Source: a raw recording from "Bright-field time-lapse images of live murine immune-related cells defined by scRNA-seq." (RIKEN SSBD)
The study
The depositors filmed single live mouse cells in bright field (Nikon Ti2-E, 20x objective), then isolated each with an automated cell picker and assigned its type by single-cell RNA sequencing. One set covers three cell lines (T cell, leukemia, hematopoietic progenitor); the other covers primary peripheral blood mononuclear cells (CD4+ T, CD8+ T and B cells).

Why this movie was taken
It is one of many single-cell recordings in a collection pairing label-free images with sequencing-defined type, and was not chosen for any event. It follows one primary blood CD8+ T cell; no treatment, stimulus or control is recorded, and medium, temperature and substrate are unknown. There is one greyscale panel, one focal plane and no reporter: brightness is optical contrast and depends on focus. There are 30 frames, 1 min apart, 0 to 29 min. The field is 32 x 32 µm, enlarged 4x (bicubic) from 100 x 100 px to 0.08 µm per pixel, so fine detail is limited by the original 0.32 µm pixels. Contrast is fixed; no frames were dropped or averaged. The crop appears re-centred on the cell in each frame (inferred), so travel across the dish cannot be read. No scale bar or clock is described.

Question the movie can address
What do the outline, size, surface and internal bright-field texture of this cell look like over 29 min, and do they change?

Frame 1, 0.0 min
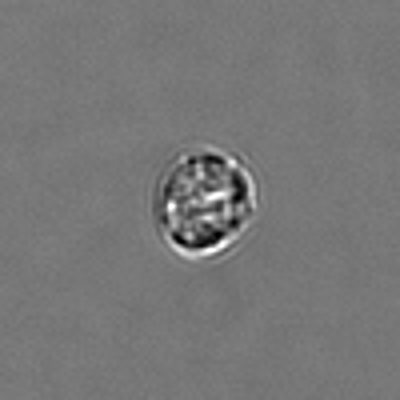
A single mouse CD8+ T cell, the cytotoxic arm of the adaptive immune system, sits alone with no neighbour to touch. In other work, circulating CD8+ T cells are mostly quiescent: a large nucleus of partly condensed chromatin nearly fills the cell, and a thin shell of cytoplasm holds a few mitochondria and the centrosome. Beneath the membrane, contractile cortical actomyosin keeps the cell round, while ERM proteins, largely active in resting leukocytes, tether membrane to cortex, maintain its tension and help build the short microvilli (PMC7073024). Chemokine or integrin signals can break that symmetry within minutes, giving a leading edge and a trailing uropod, while antigen receptor signalling drives growth over many hours to days. No such stimulus is recorded here, so the movie asks how much the cell reshapes itself unprompted in half an hour.

At the start the cell is compact and unpolarised, about 7.5 by 8.5 µm including its bright rim. That fits an unblasted lymphocyte: human naive CD8+ T cells average about 194 µm³, a sphere about 7 µm wide, and more than quadruple in volume after a week of activation (PMC10225623). Its continuous, refractile edge suggests an intact membrane, although no viability dye confirms this. One flank is slightly angular, perhaps from local cortical tension or a small bulge, but there is no lamellipodium, uropod or large bleb. The coarse interior mottling probably combines chromatin clumps, organelles and surface folds, which bright field cannot separate.

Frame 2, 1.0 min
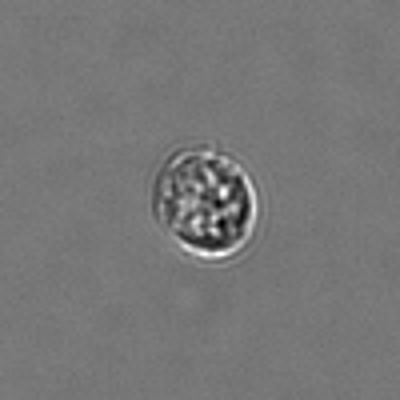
The CD8+ T cell has lost its angular flank within a minute and now has a smoother curve there, while staying about the same size, so there is no sign of swelling or growth. The side that was angular is now rounded, and a flatter stretch lies on the roughly opposite lower flank. Either cortical actomyosin relaxed a small local bulge, or the cell turned and shows a different profile.

The interior has changed more: the elongated bright streak across the middle is gone, replaced by scattered compact spots that cannot be matched one to one with the earlier pattern. Mitochondria and vesicles can move a micron or so in a minute, but chromatin domains in other cells usually shift much less. Rolling of a loosely attached cell, which would bring a new face into view, is therefore probably a large part of this, although a small focus change could also alter the texture. The cell still shows no sustained front or rear.

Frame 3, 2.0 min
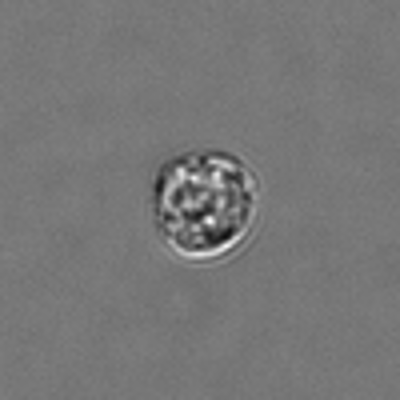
The CD8+ T cell keeps its projected size nearly constant, at just over 8 µm across, while its outline and interior change again, so it is restless without polarising. The flatter lower flank seen a minute ago has rounded out, and a slight shoulder now sits on the upper flank across the cell. A flattening that lasts only a minute suggests small local shifts in cortical tension or a cell turning in place, not a stable rear.

The refractile rim is still strongest along the lower and lower right edge, as in the first two frames, and has faded or darkened elsewhere. Because the same side stays bright while outline and interior change, the uneven rim may come from slightly oblique illumination or a fixed resting tilt; it is weak evidence that the cell rolled. The interior spots are again rearranged, and pale arcs now partly enclose a mottled centre. These may follow the nuclear margin or surface folds, but without a nuclear label neither can be assigned. No lamellipodium, uropod or large bleb has formed.

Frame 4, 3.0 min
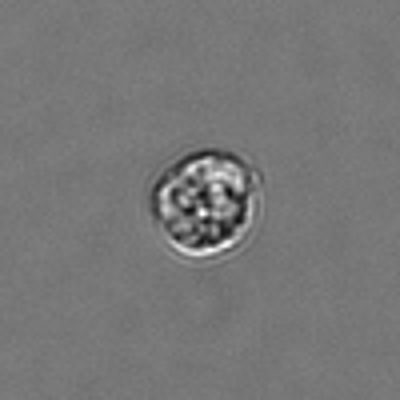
The CD8+ T cell may be pushing out a very small surface protrusion while its body stays about 8 µm across. A pale patch already lay at its upper right edge, and there a nub about 1 µm across now sits just outside the dark margin. A small bleb, where membrane lifts off the actin cortex, or a ruffle or fold turned into profile would all look like this. It must persist or grow to count as an event. The opposite upper flank has flattened slightly, so the cortex is still shifting without setting up a front and rear.

The interior is again reorganised, although a bright spot near the centre may be the same one, moved by less than a micron. The rim stays bright below and dark above despite this rearrangement, which further favours slightly oblique illumination, or a fixed resting tilt, as the source of the uneven rim.

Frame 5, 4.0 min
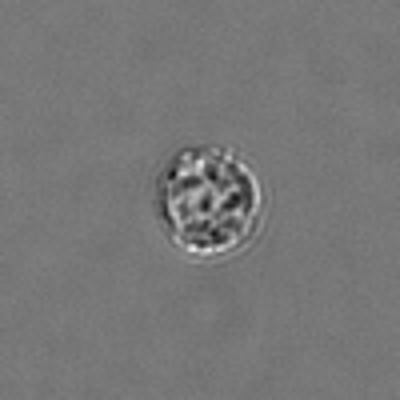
The CD8+ T cell now has an irregular surface on its top side, while its body stays about 8 to 9 µm across. The nub at the upper right is gone and a smooth rim runs through that site, so it did not persist there. Instead, several spots, each under 1 µm, break up the top edge, which was a continuous dark margin a minute ago. A cluster of small ruffles, microvilli or tiny blebs could produce this, driven by local actin turnover or weak cortical attachment. Alternatively, the cell turned and brought an already rough patch, perhaps including the nub, into profile.

The interior now shows broad dark patches separated by a pale network, and the bright central spot can no longer be followed, so rolling or a focus change remains likely. The rim is bright from the bottom up the right flank, as it was in the first two frames, so a fixed oblique illumination still accounts for much of its unevenness; its weaker contrast suggests a small focus shift. The roughness is confined to one side, but no lamellipodium or uropod accompanies it.

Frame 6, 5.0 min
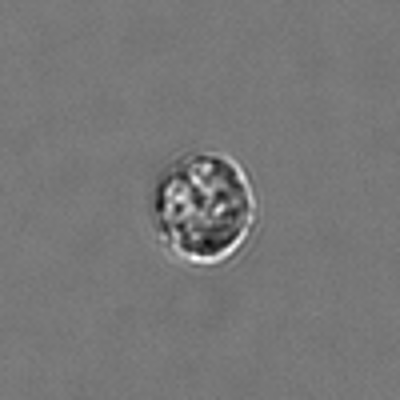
The CD8+ T cell has smoothed the top surface that was rough a minute ago, while its outline stays at about 8 by 9 µm, so there is no measurable swelling or shrinkage. A continuous rim now runs over the top and down the right flank. The upper left flank has flattened, with a shallow notch where a dark groove separates two pale, mottled patches. Small ruffles or blebs could have been retracted as cortical actin reassembled beneath them. Equally, the rough patch may have rolled onto the face of the cell, and the pale patches could be part of it seen from above; their texture alone cannot prove this.

A spot under 1 µm now interrupts the lower left margin, so fine surface irregularity has appeared at a third site. No single site has yet kept a protrusion from one minute to the next, which argues against a stable leading edge. The notch could be a surface fold or a local cortical contraction, and would need to persist to suggest polarisation.

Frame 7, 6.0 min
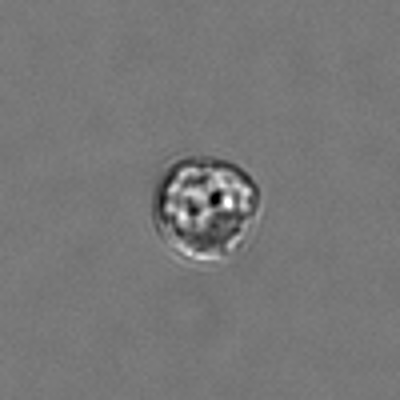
The CD8+ T cell has lost the notch on its upper left flank within a minute, so this was not the start of a lasting constriction or a rear. That flank is now evenly curved, and the small spot at the lower left margin is gone too. Meanwhile the right flank has become a blunt corner, with a flatter stretch below it where the bright rim is broken. The cell remains about 8 to 9 µm across, so the shape shifts without a clear change in size. Cortical tension may have relaxed on one side while the cortex bulged on the other, or the cell may have rolled and moved its folds out of profile.

Inside, a dark and a very bright spot, each under 1 µm, now sit side by side right of the centre. A weaker dark and bright pair already lay close by a minute ago, and the interior as a whole matches the previous minute better than in any interval so far, so these may be the same structures in sharper focus and slightly turned. They could be two structures or the two sides of one refractile granule, droplet or fold. The right rim has darkened again, which also fits turning or a focus change. The corner is too small and too new to call a leading edge.

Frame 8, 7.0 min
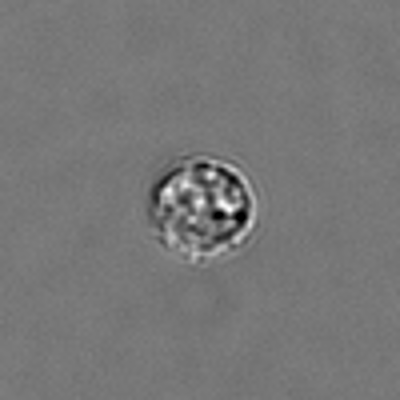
The CD8+ T cell has lost the blunt corner on its right flank and is round and smooth there, while its lower left margin has become rough. It is still about 8.5 µm across, so it rearranges its surface without visibly changing size. Several submicron spots and a tiny projection at the bottom replace the smooth bright rim that was there a minute ago. Small ruffles, microvilli or blebs could form this quickly. However, the patch resembles the one on the top side at 4 min, so a single rough region carried around by rolling is also plausible; steady movement around the edge would support that.

Inside, two dark submicron spots now lie near the right flank, with a bright patch above them. If these include the earlier dark and bright pair, its arrangement has changed, which makes a single refractile granule less likely, though the spots cannot be matched securely. The cell has no lamellipodium or uropod.

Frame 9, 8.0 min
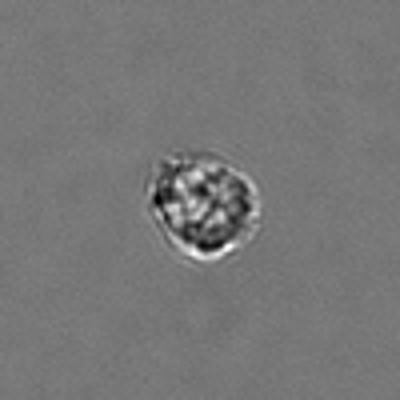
The CD8+ T cell has smoothed its lower left margin and now carries its roughness on the upper left flank, still without a lasting front or rear. A small angular projection, about 1 µm across with fine spots, stands there where the edge was smooth a minute ago, while an unbroken bright rim follows the lower left side, now slightly straightened. Clockwise turning by roughly a quarter turn could carry one rough patch between these sites. Local retraction of tiny ruffles or blebs and growth of new ones would look the same, and the irregular sequence of earlier sites does not show steady rolling.

The two very dark internal spots are no longer recognisable. A dark crescent at the bottom lies where such a turn would bring them, but its shape differs and the surrounding mottling does not match, so in-plane turning alone is insufficient; tilting or a focus change probably contributes. The cell remains about 8.5 to 9 µm across, with no clear swelling.

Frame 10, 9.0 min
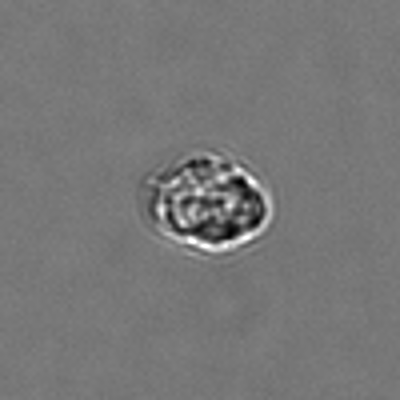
The CD8+ T cell has made its clearest shape change so far, stretching from nearly round to an oval of about 10 by 8 µm. It lengthens in one direction and narrows slightly in the other, and its projected area rises by about 7%. A cell that flattens, spreads a thin margin or shows a broader face could gain this area at constant volume, so swelling is not shown. Uneven cortical actomyosin tension could stretch it in a minute, though a flattened cell turning to show another profile could too.

The left end now has a double contour: a dark inner arc, a bright band, then a fainter margin roughly 1 µm outside. This could be a thin ruffle, a shallow bleb or cytoplasm beyond the nucleus. A fine projection about 1 µm long stands above it, close to last minute's angular projection. If they are the same, this is the first protrusion to persist, and its slight counter-clockwise shift weakens my suggestion of steady clockwise rolling. The opposite end is smooth and blunt. The asymmetry could be early polarisation, but neither end can yet be called front or rear.

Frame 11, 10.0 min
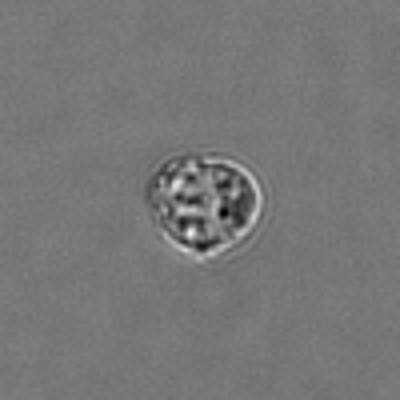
The CD8+ T cell has largely undone its elongation within a minute, returning from an oval of about 10 by 8 µm to roughly 9 by 8.5 µm. This argues against a committed switch to a polarised, migrating shape. Cortical tension may have evened out, or the cell may have turned to show a rounder profile; its projected area falls back by about 6% to its earlier level, so the gain was not lasting growth.

The fine projection and the double contour at the left end are gone, so the projection lasted two frames at most. That side is still irregular, with submicron spots along a faint margin, while the opposite side keeps a smooth rim. Roughness has now stayed on the left or upper left for three frames, which hints at a longer-lived surface asymmetry, though not a front or rear. The lower edge, already slightly angular, has sharpened into a blunt point, perhaps a local cortical bulge or attachment site.

The interior now shows separate spots, including a very dark one, instead of broad dark patches; turning or refocusing could explain this.

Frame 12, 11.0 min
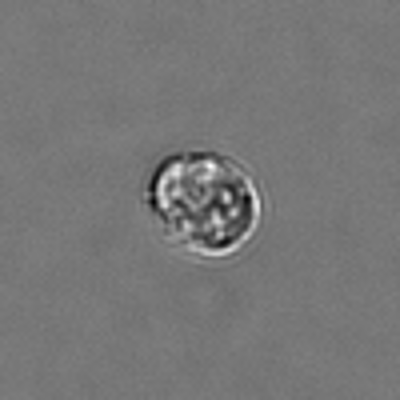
The CD8+ T cell has lost the blunt point on its lower edge within a minute and is evenly curved there, so a lasting bulge or attachment site is unlikely. Its well-defined outline is oval again, roughly 9.5 by 8 µm, but now longest from upper left to lower right, along a different axis from the earlier stretch. Its projected area is unchanged, with no sign of swelling. The part of the oval that looks narrow is where the lower left margin is faint, so a thin or out-of-focus edge may exaggerate it.

Its roughness has shifted from the left and upper left to the lower left, where the margin is now faint and broken; only a submicron spot remains on the left edge. The upper left has become a smooth dark margin with a pale crescent inside. This weakens my suggestion of a surface asymmetry fixed at one site. A modest counter-clockwise turn could carry the same rough patch along, but local retraction and regrowth of small ruffles or blebs would look similar.

The interior has changed from separate spots to a pale upper part and a dark, spotted lower part that do not match by rotation alone, so tilting or refocusing probably contributes. There is still no lamellipodium or uropod.

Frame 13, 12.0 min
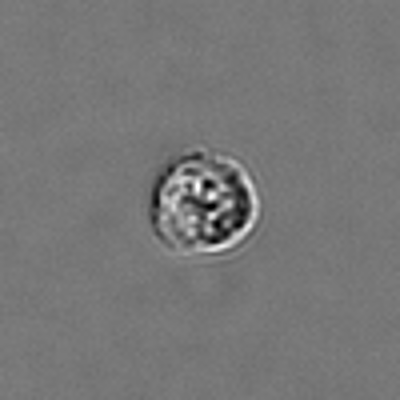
The CD8+ T cell has smoothed its lower left margin and returned to a nearly round profile about 8.5 µm across, so within a minute it has repaired or hidden its roughest stretch without visible swelling. The faint, broken edge there is now a thin, continuous contour. Meanwhile the upper left margin has become slightly beaded, and a submicron step interrupts the rim at the top. Small ruffles or membrane folds could have been retracted below and formed above as cortical actin turned over.

A modest counter-clockwise turn should have carried the rough patch toward the bottom, where the rim is smooth, so my suggestion that in-plane turning moved it is weakened. The interior stays paler on the upper left and darker on the lower right, as it has throughout, so this broad shading says little about turning. A dark, curved band and sharper spots now cross the centre without clear predecessors; tilting or refocusing could expose them. The cell has not polarised.

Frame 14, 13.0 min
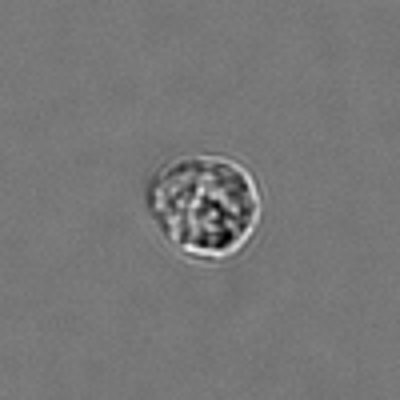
The CD8+ T cell has smoothed its upper surface and flattened its lower left flank within a minute, while staying at about 9 by 8 µm with no sign of swelling. The beaded margin and the small step at the top have given way to an even rim, so those ruffles or folds were retracted, or turned out of profile, as quickly as earlier ones. The lower left edge now runs nearly straight from a blunt left end to a corner where the bright lower rim stops abruptly. Local cortical contraction could pull that flank straight, but a cell tilted to show a flatter face would look the same.

The curved central band is gone and the fine spots are rearranged, yet the left side remains paler and the lower right darker, as in every frame so far. Because this shading keeps its direction while the fine pattern is replaced, it probably comes from uneven illumination or a fixed tilt and cannot be used to judge whether the cell turned. The blunt end and flat flank are too new to indicate polarisation.

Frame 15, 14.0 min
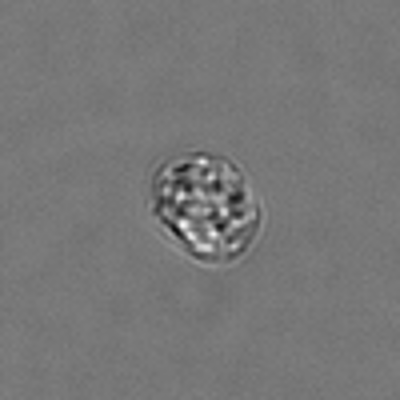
The CD8+ T cell has kept its flat lower left flank for a second minute and may be bulging at its lower right, so some asymmetry now outlasts one frame. The flank is still nearly straight and is backed by a sharper dark line, as expected if local cortical tension or a membrane fold is holding it. A cell still tilted to show a flatter face remains possible.

At the lower right, a step breaks the flank where a cap about 4 µm long and 1 to 1.5 µm deep begins, separated from the body by a pale oblique streak. A broad, shallow bleb could look like this, with the streak marking the old cortex, but the cap is mottled rather than clear, so a ruffle or overlapping fold is equally plausible.

The bright rim has turned mostly dark and the interior spots are rearranged, so a focus shift probably exaggerates these contours. The cell remains about 9 µm across, without clear swelling or a definite front.

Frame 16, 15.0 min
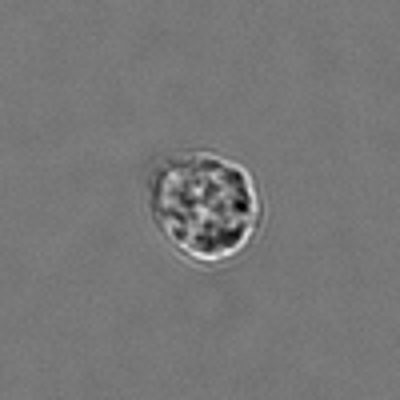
The CD8+ T cell has lost the possible cap at its lower right within a minute and is nearly round again, about 8.5 µm across, so no lasting bleb or polarised end formed. A smooth, bright rim now crosses the site of the step and oblique streak. A shallow bleb could have been drawn back as cortical actin reassembled; in other cells blebs expand for 10 to 30 s and retract over 1 to 2 min (PMC4632591). But the rim brightened along most of the right and lower edge at the same time, so refocusing or tilting may instead have removed a fold from view. The flat lower left flank has also become more curved, so any local contraction there lasted about two frames.

Roughness has returned to the upper left, where the margin is faint and broken, with dark fragments just outside the pale interior. Small ruffles or folds have appeared in this region before, so it may be a recurring weak or active patch of cortex. However, the rim has been faint or dark on this side almost throughout, which could make an ordinary edge look broken. The interior is again paler on the left and darker at the lower right; this shading was missing only at 14 min, which points to a brief focus or tilt change then.

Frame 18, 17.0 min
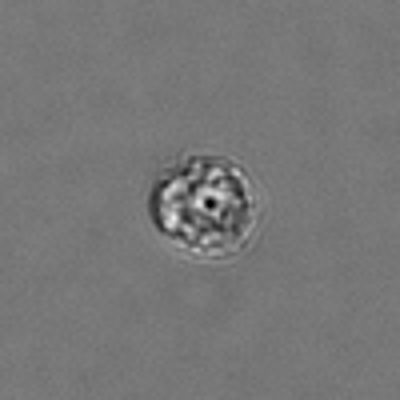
The CD8+ T cell has drawn its ragged upper left surface into a smoother, darker margin and developed a notch beside it, at about 8 to 8.5 µm across and without swelling. At 16 min a dark arc lay on the upper left, next to a shallow dip at the top. By 17 min the arc borders the left side and the notch, now clearer, lies at the upper left. Both shift by about 30 degrees, which suggests a modest counter-clockwise turn of a contracted or folded patch of cortex, although the interior does not follow as a unit. The lower right flank straightened at 16 min and has partly rounded again.

A very dark spot under 1 µm, surrounded by a pale zone, now sits near the centre. It could be a granule, vesicle, droplet or surface pit, but bright field cannot identify it. The right and lower rim faded in the same minute, and the apparent area dipped by about 8% as it did, so a focus shift or tilt could have revealed the spot and trimmed the outline without real shrinkage.

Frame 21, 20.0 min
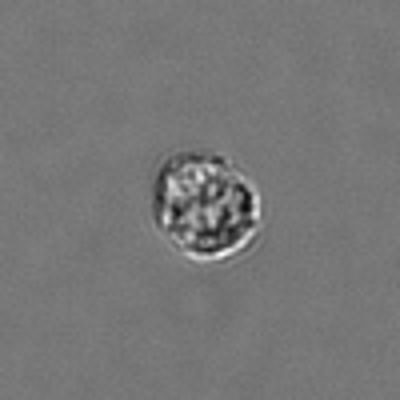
The CD8+ T cell briefly puts out a surface projection and withdraws it, keeping its size at about 8.5 to 9 µm. At 18 min a process about 1 µm long stands on a rough top edge. By 19 min a shallow notch marks that region instead, and by 20 min both are gone. A small actin-driven ruffle, a bleb or a fold turned through profile could each do this; none sets up a lasting front. The upper right flank is now flatter, perhaps from a local shift in cortical tension.

The very dark spot stays within about a micron of the centre through 19 min, even as the lower rim brightens strongly. That weakens my suggestion that a focus shift alone revealed it, and favours a real granule, vesicle or pit. Two other dark spots at 18 and 19 min may also be the same pair, but their spacing changes, so the cell did not simply turn in plane. By 20 min the central spot is no longer recognisable; it may have moved out of focus or been carried away by tilting.

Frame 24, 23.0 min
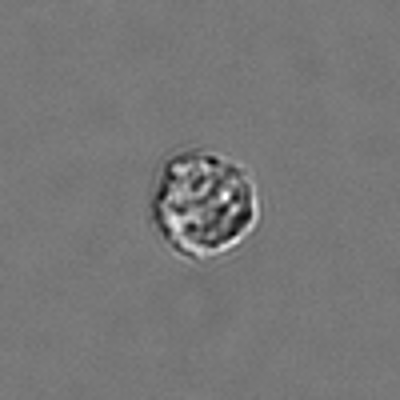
The CD8+ T cell briefly becomes polygonal and then rounds up again, staying about 8.5 to 9 µm across, so it redistributes its surface without clear swelling. It is round at 21 min. By 22 min the lower left flank is straight or slightly indented, corners bound it, and a nub under 1 µm stands at the upper right. By 23 min that flank is convex and the nub is gone, leaving a blunt point at the bottom and a small indentation at the upper left. Patchy cortical actomyosin contraction, with brief ruffling or blebbing, could do this, as could a folded cell tilting; the short lifetime argues against polarisation.

A dark central patch at 21 min could be the earlier spot returning, but it is broader. At 22 min dark and pale arcs encircle the centre, then give way to separate spots. They might trace a nuclear margin or fold, but a focus shift can also create rings, so they do not show nuclear reorganisation.

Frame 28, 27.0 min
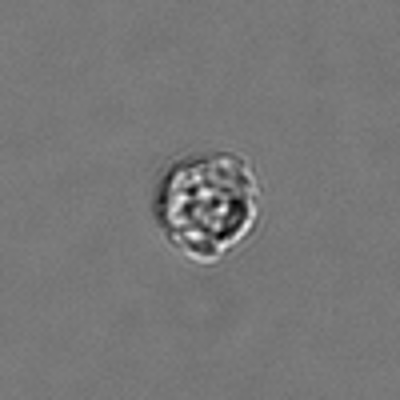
The CD8+ T cell deforms more strongly late in this interval, ending with a distinct lobe on its lower edge but no established front or rear. Its outline is nearly round at 24 and 25 min, with a notch at the upper left at 25 min. By 26 min it is a sideways oval of roughly 8.5 by 7.5 µm, slightly indented at the lower left. By 27 min it is less elongated overall, but a lobe about 3 µm wide projects about 1 µm from the lower edge, with a cleft on one side. A smaller bulge lies at the upper right.

Uneven cortical contraction could squeeze out a bleb, although a tilted fold or ruffle would look similar. The dark lower right interior stays in place as the shape changes, but that shading has been there in nearly every frame, so it cannot show whether the cell turned. The similar cap at 14 min vanished within a minute, so this lobe must persist to suggest polarisation. There is no clear swelling.

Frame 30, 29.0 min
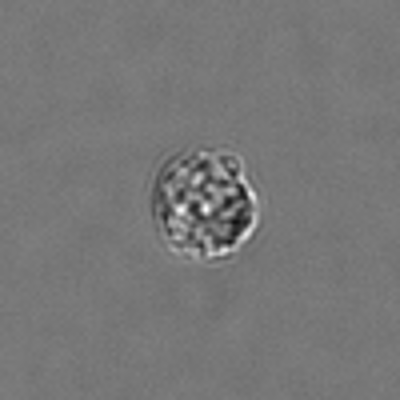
The CD8+ T cell loses the lobe on its lower edge within a minute and ends nearly round, about 8.5 by 9 µm, so the stronger deformation at 27 min did not start lasting polarisation. By 28 min a smooth, bright rim crosses the lobe's site, while a small corner stands on the upper right flank. By 29 min a rounded bump about 1.5 µm across, with a dark centre and a notch below it, sits slightly higher on that side. Cortical actin may have drawn in one bleb while another formed, but a fold turning through profile also fits.

Two bright spots flanking a dark one near the centre keep a spacing of about 2 µm while their line turns from upright to sideways. If they are the same, the cell or its contents rotated, yet the surrounding texture does not follow.

Over 29 min the cell repeatedly reshapes its surface without clear growth or a stable front and rear. This fits a quiescent lymphocyte with a restless cortex, though rolling and focus changes cannot be separated from it.

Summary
In other work, a circulating CD8+ T cell is mostly quiescent. Contractile actomyosin beneath its membrane holds it nearly round, while local actin assembly or membrane detachment can raise ruffles and blebs.

Here the cell starts compact, about 7.5 by 8.5 µm, and repeatedly reshapes its surface without growing. Roughness appears at the top at 4 min and a notch at the upper left at 5 min, both gone a minute later. The cell stretches to about 10 by 8 µm at 9 min, with a brief 7% gain in projected area, and largely recovers by 10 min; a weaker elongation along another axis shows at 11 min. A flattened flank lasts from 13 to 14 min, and a shallow cap is seen only at 14 min, when focus or tilt also changes. The strongest late deformation, a lower lobe at 27 min, is gone at 28 min. The cell ends nearly round, with a small bump on its upper right at 29 min. No lasting front or uropod forms. Uneven cortical tension with brief ruffling or blebbing probably contributes, but rolling, tilting and focus shifts could produce many of the same changes.

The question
The movie answers this partly. The cell's outline changes clearly but keeps returning toward round: compare 0, 9, 10, 15, 27 and 29 min. Its length-to-width ratio peaks near 1.3, whereas two other CD8+ T cells in the collection, filmed the same way, exceed 2 with long protrusions. Its surface alternates between smooth rim and small irregularities, as at 4, 10, 15 and 29 min. Its projected area, measured alike in every frame, varies by about 3% around a steady mean, with no trend; the small dips and rises partly follow rim contrast, and therefore focus. Volume cannot be measured. The interior stays coarsely mottled, but its detailed pattern is replaced almost every minute: neighbouring frames match no better than distant ones, even after allowing for turning in plane. A third CD8+ T cell in the collection often keeps its pattern for a minute, so the one-minute interval alone does not explain the loss. One focal plane cannot tell whether organelles moved, the cell tilted or rolled, or focus changed. The images alone do not show activation state, viability or T cell identity.

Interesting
1. The cell's projections, notches and lobes usually last one or two frames (9 to 10, 14 to 15, 27 to 28 min). This could reflect rapid bleb or ruffle turnover: in other cells blebs expand in 10 to 30 s and retract in 1 to 2 min (PMC4632591), and partial loss of Arp2/3 lowers cortical tension and causes blebbing in mouse CD8+ effector T cells (PMC7028084). I am confident of the short visibility, less so of the cause, because one frame a minute is too slow to follow such events. Imaging F-actin and membrane in 3D every few seconds, with and without myosin or Arp2/3 inhibition, would test it.

2. The cell's rim is brighter at the lower right than at the upper left in every frame, though only weakly at 14 min, and its interior shading keeps a matching direction except then. Because this direction holds while texture and outline change, slightly oblique illumination at this spot in the dish, or a fixed resting tilt, is the likeliest source. The upper left often looks rough or notched (8 to 10, 15 to 17, 25 min), but the faint rim there makes a weak cortical patch a low-confidence reading. The direction differs in other recordings, so it is not a fixed property of the microscope. Rotating the dish and labelling ERM proteins, nucleus and centrosome would separate these.

3. A very dark central spot persists from 17 to 19 min, staying within about a micron of the centre while surrounding texture changes. It could be a granule, vesicle, droplet or surface pit. Dark spots also appear near the centre at 6 and 12 min without lasting, so persistence is only moderately convincing, and identity is unknown. Z-stacks with lysosome, lipid and membrane dyes would help.

